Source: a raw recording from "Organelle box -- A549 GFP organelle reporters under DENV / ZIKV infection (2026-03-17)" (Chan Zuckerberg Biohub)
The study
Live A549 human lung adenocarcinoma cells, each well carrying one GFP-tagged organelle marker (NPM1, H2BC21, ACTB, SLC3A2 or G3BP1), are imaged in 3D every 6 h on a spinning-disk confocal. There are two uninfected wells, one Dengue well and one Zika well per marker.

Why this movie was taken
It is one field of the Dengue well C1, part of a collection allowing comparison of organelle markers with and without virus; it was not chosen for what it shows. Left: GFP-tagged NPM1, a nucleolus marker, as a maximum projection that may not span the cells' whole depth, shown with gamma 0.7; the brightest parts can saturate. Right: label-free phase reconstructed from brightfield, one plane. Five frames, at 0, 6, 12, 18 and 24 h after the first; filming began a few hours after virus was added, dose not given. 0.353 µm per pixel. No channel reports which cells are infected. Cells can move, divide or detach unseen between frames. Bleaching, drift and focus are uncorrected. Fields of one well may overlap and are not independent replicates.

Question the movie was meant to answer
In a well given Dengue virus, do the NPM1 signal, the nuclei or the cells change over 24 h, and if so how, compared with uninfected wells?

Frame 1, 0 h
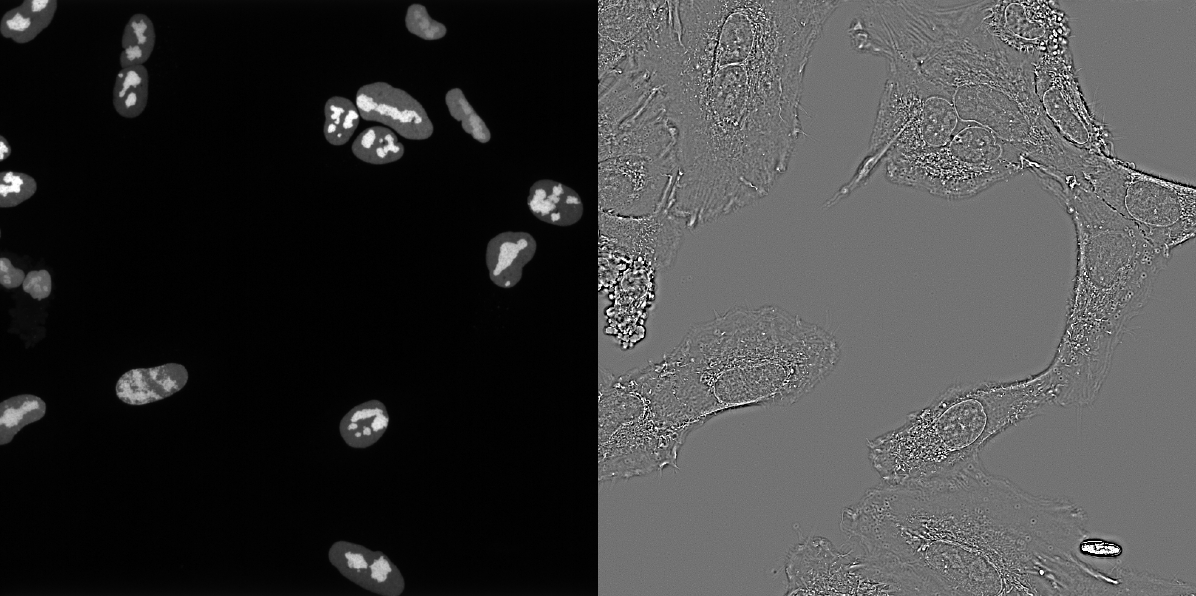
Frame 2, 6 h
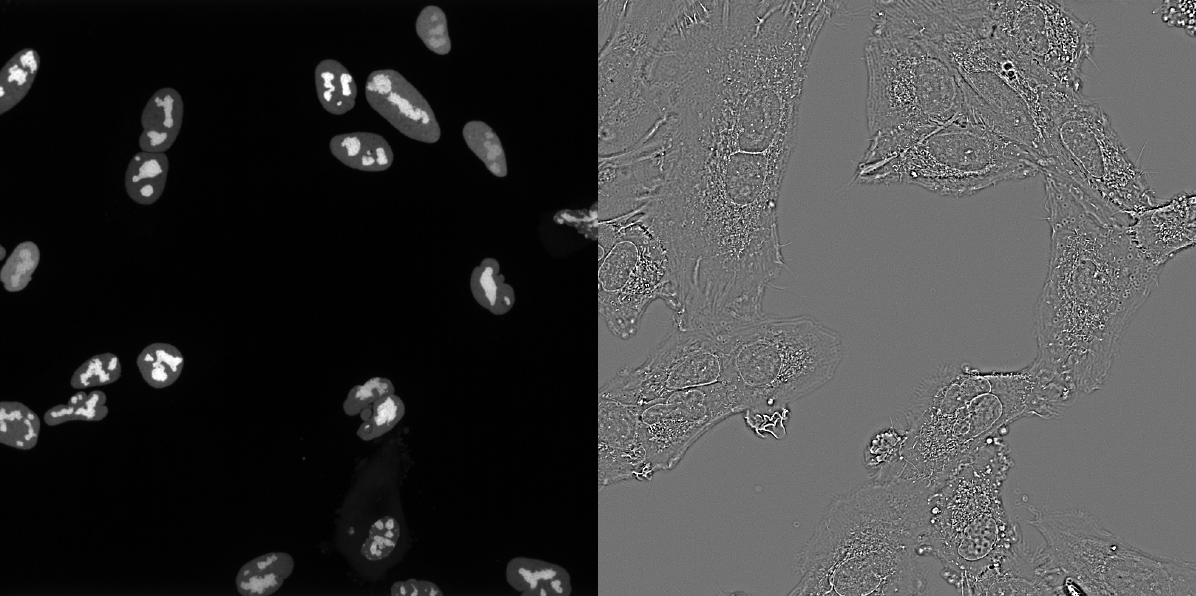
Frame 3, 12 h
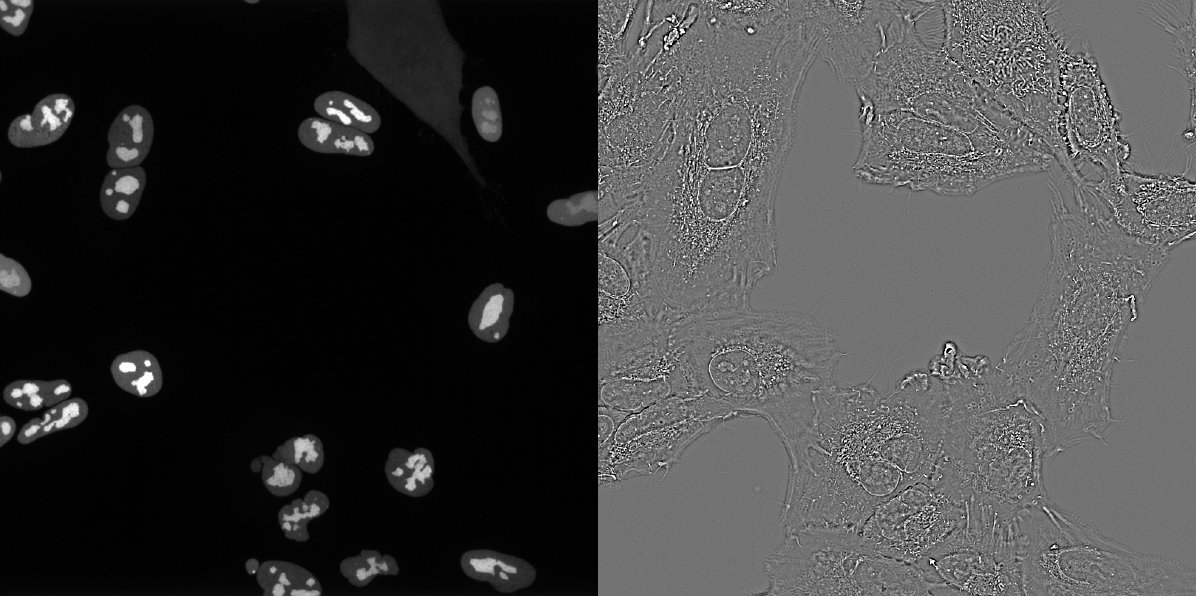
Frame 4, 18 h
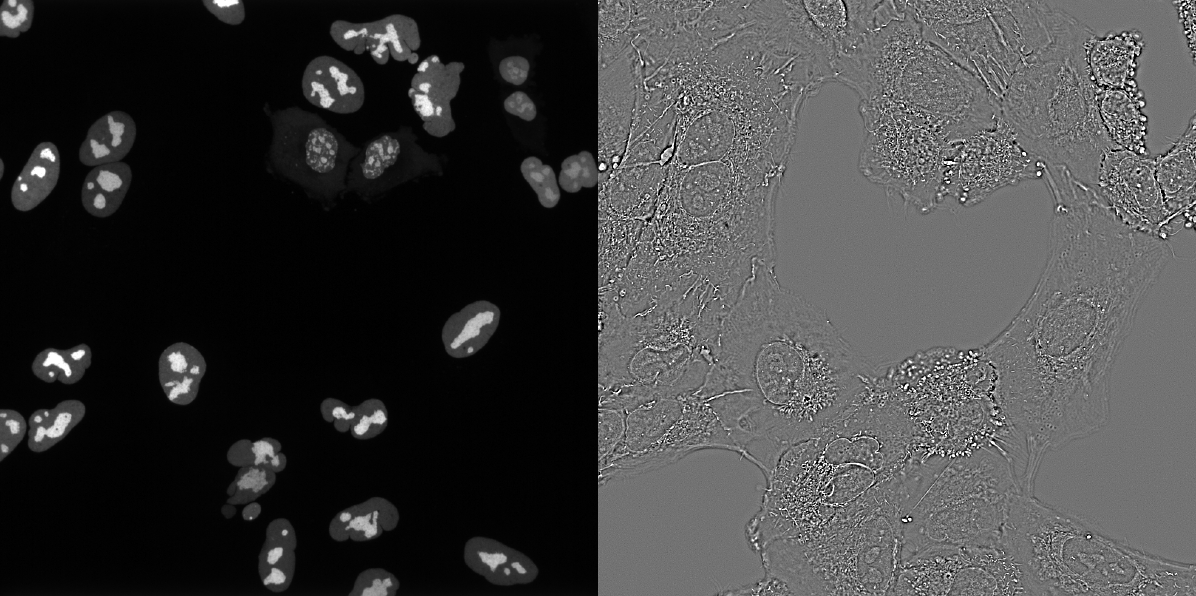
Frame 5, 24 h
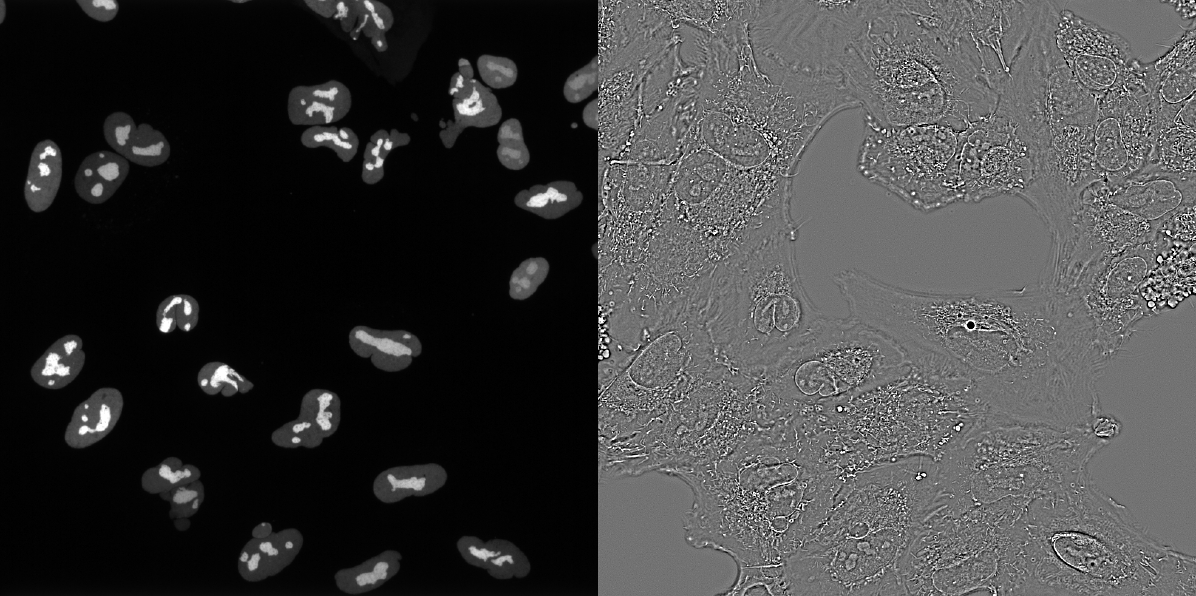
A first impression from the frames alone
A flat, tailed cell has no NPM1 compartment, and large lobed nuclei appear nearby 6 h later. Seen: at 12 h NPM1 evenly fills a spread, tapering cell, with no nucleolus, nuclear rim or bright chromosome-like outline. At 18 h it is gone and two large, strongly lobed nuclei with bright nucleoli lie near its place. Known: mitosis releases nucleolar NPM1, some NPM1 coats mitotic chromosomes, and cells that cannot round have spindle defects. Inference: flat mitosis, followed by slippage or scattered chromosome re-encapsulation, would explain both diffuse NPM1 and nuclei too large to be ordinary halves. One large lobed nucleus could be the slipped cell and the other a neighbour. The 6 h gap leaves the link unproven.

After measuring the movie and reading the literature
The flat cell is probably just dividing
One spread cell filled evenly with nucleolar protein is most likely in mid-division without having fully rounded up, and the two large lobed nuclei seen six hours later may be its daughters; one uninfected field shows a similar sequence.

What cannot be tested comes first. There is no DNA label, no tracking across 6 h and no 3D stack, so lineage, ploidy, cytokinesis and the cause of the lobes stay inferred. This is one cell and one pair of nuclei.

Both parts of the observation are real. At 12 h NPM1 fills a spread cell almost evenly (CV 0.17), without nucleolus or bright rim, over at least 1373 µm² although cut by the frame edge. The phase panel adds what the reader lacked: no envelope outline, but a rosette about 19 µm across of thick curved rods, many pointing outward. Condensed chromosomes in prometaphase should look like that. GFP shows a faint dark imprint there, and strands resembling retraction fibres lie outside the cell, so it has pulled in without becoming a ball. Mitosis is very likely. The GFP-phase anticorrelation is weak support: it is as strong in a whorl elsewhere in the cell and near zero in a clear metaphase control.

At 6 h an exceptionally large smooth nucleus (393 µm²) sat 20 µm away; it alone of the three bright neighbours is missing at 12 h. At 18 h the lobed nuclei match in area (364, 348 µm²), total GFP (198, 197) and nucleoplasm (38.1, 37.3); 1 of 5,967 same-frame pairs matches so closely. But the limits were set afterwards, and 0 of 2 evident sister pairs in that frame would pass. Phase suggests a border between the lobed nuclei. Sisters are the simplest reading, not a proven one. A giant mother explains much of their size, but 0.9 of her area each exceeds the 0.64 of another pair, so slippage is not excluded.

Flat mitosis does not need virus: 1 of 2 uninfected fields has a spread cell with diffuse NPM1 and a metaphase plate at 18 h, with two notched, sister-like nuclei there at 24 h. The Zika field has a similar metaphase. Lobed nuclei are common without virus (22% and 25%), though this dengue field (33%) and Zika (44%) are higher; one well per virus cannot test that.

Projection matters. A maximum projection can hide chromosome shadows or blur a thin NPM1 coat, and makes summed GFP unreliable; it may not span the cell. It does not explain the rods or missing envelope, seen in single-plane phase.

The record reports none of this and no paper was found. NPM1 release at mitosis (PMC4032110) and harms of imposed flat mitosis (PMC7423972) are known. What is left is a new example.

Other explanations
1. Mitotic slippage or scattered-chromosome re-encapsulation giving one lobed nucleus, the other a neighbour, about 17%. For: each nucleus is nearly as large as the presumed mother, and lobes fit poorly gathered chromosomes. Against: two closely matched nuclei, an apparent border between them, 1 uninfected flat mitosis apparently ending in two nuclei. Not excluded.
2. The lobed pair came from outside the field and the mitotic cell left through the top, about 14%. For: the cell is cut by the edge and nobody tracked it. Against: the giant nucleus disappears at the right time and the nucleoplasm levels are similar (40.8 against 38.1 and 37.3).
3. Interphase cell with cytoplasmic NPM1 (stress, envelope rupture, dying), about 6%. Against: no nucleus in GFP or phase; the cell is not shrunken or blebbed.
4. A dengue effect, about 3%; cannot be tested properly with one well per virus and no infection marker. Against: 1 of 2 uninfected fields has a flat mitosis. Nuclei with solidity below 0.9: uninfected 22% of 100 and 25% of 92; dengue 33% of 82 (this movie), 30% of 94 and 23% of 83; Zika 44% of 126. The main movie and Zika are at the high end, and touching nuclei can count as lobed, so a modest virus effect on lobing is not excluded.
5. Focus, saturation or splicing artefact, under 1%: neighbours are sharp and sequential.

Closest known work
Nearest: PMC7423972 (opened in passages), a review: adherent cells normally round at mitosis, held by retraction fibres; cells kept flat have chromosome-capture failure, prolonged arrest and multipolar division. Same: flat mitosis. Different: there flatness is imposed, here it is spontaneous and errors are unproven.
PMC4032110 (opened in passages): NPM1/B23 leaves the nucleolus at mitosis and joins the perichromosomal layer; GFP-B23 filmed in HeLa. Same: nucleolar release. Different: here no bright coat is resolved in the projection.
PMC7158149 (opened in passages): enlarged astrocytes with abnormal mitosis, no cytokinesis and micronuclei, attributed partly to shape constraint. Same idea as the slippage rival; different cells.
PMC6199859 (opened in passages): flattened polyploid giant A549 cells under staurosporine. Same line; drug-induced and almost non-dividing.
PMC5180086 (opening only): Zika and abnormal mitosis in neural progenitors. PMC9957731 and PMC7063569 (openings only): polyploid giant cell mitosis; rounding under confinement.
Left as new: only an example, three clear flat mitoses in NPM1-GFP A549 cells, one with chromosome-like rods visible without a label.

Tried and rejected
GFP-phase anticorrelation as proof of chromosomes: not specific (-0.44 in a whorl elsewhere in the cell) and not sensitive (-0.06 in the clear metaphase of uninfected2_5; -0.34 in ZIKV_5). Sister matching: post hoc limits, and 0 of 2 evident sister pairs pass, so it is supporting evidence only. Integrated GFP as a lineage balance (mother 240, diffuse cell at least 147, daughters 198 + 197): the image is a maximum projection and the cell is cut off, and the daughters' sum exceeds the mother. Dim top nucleus as mother: unlikely, 77 against at least 147, with the same projection caveat. Automatic count of diffuse cells: it also picked up post-mitotic cytoplasm and dark gaps between nuclei, so cells were judged by eye. Cytoplasmic NPM1 around a lobed nucleus at the top edge at 24 h (ring grey 11.3) is unexplained; its identity with the 18 h nucleus is unproven.

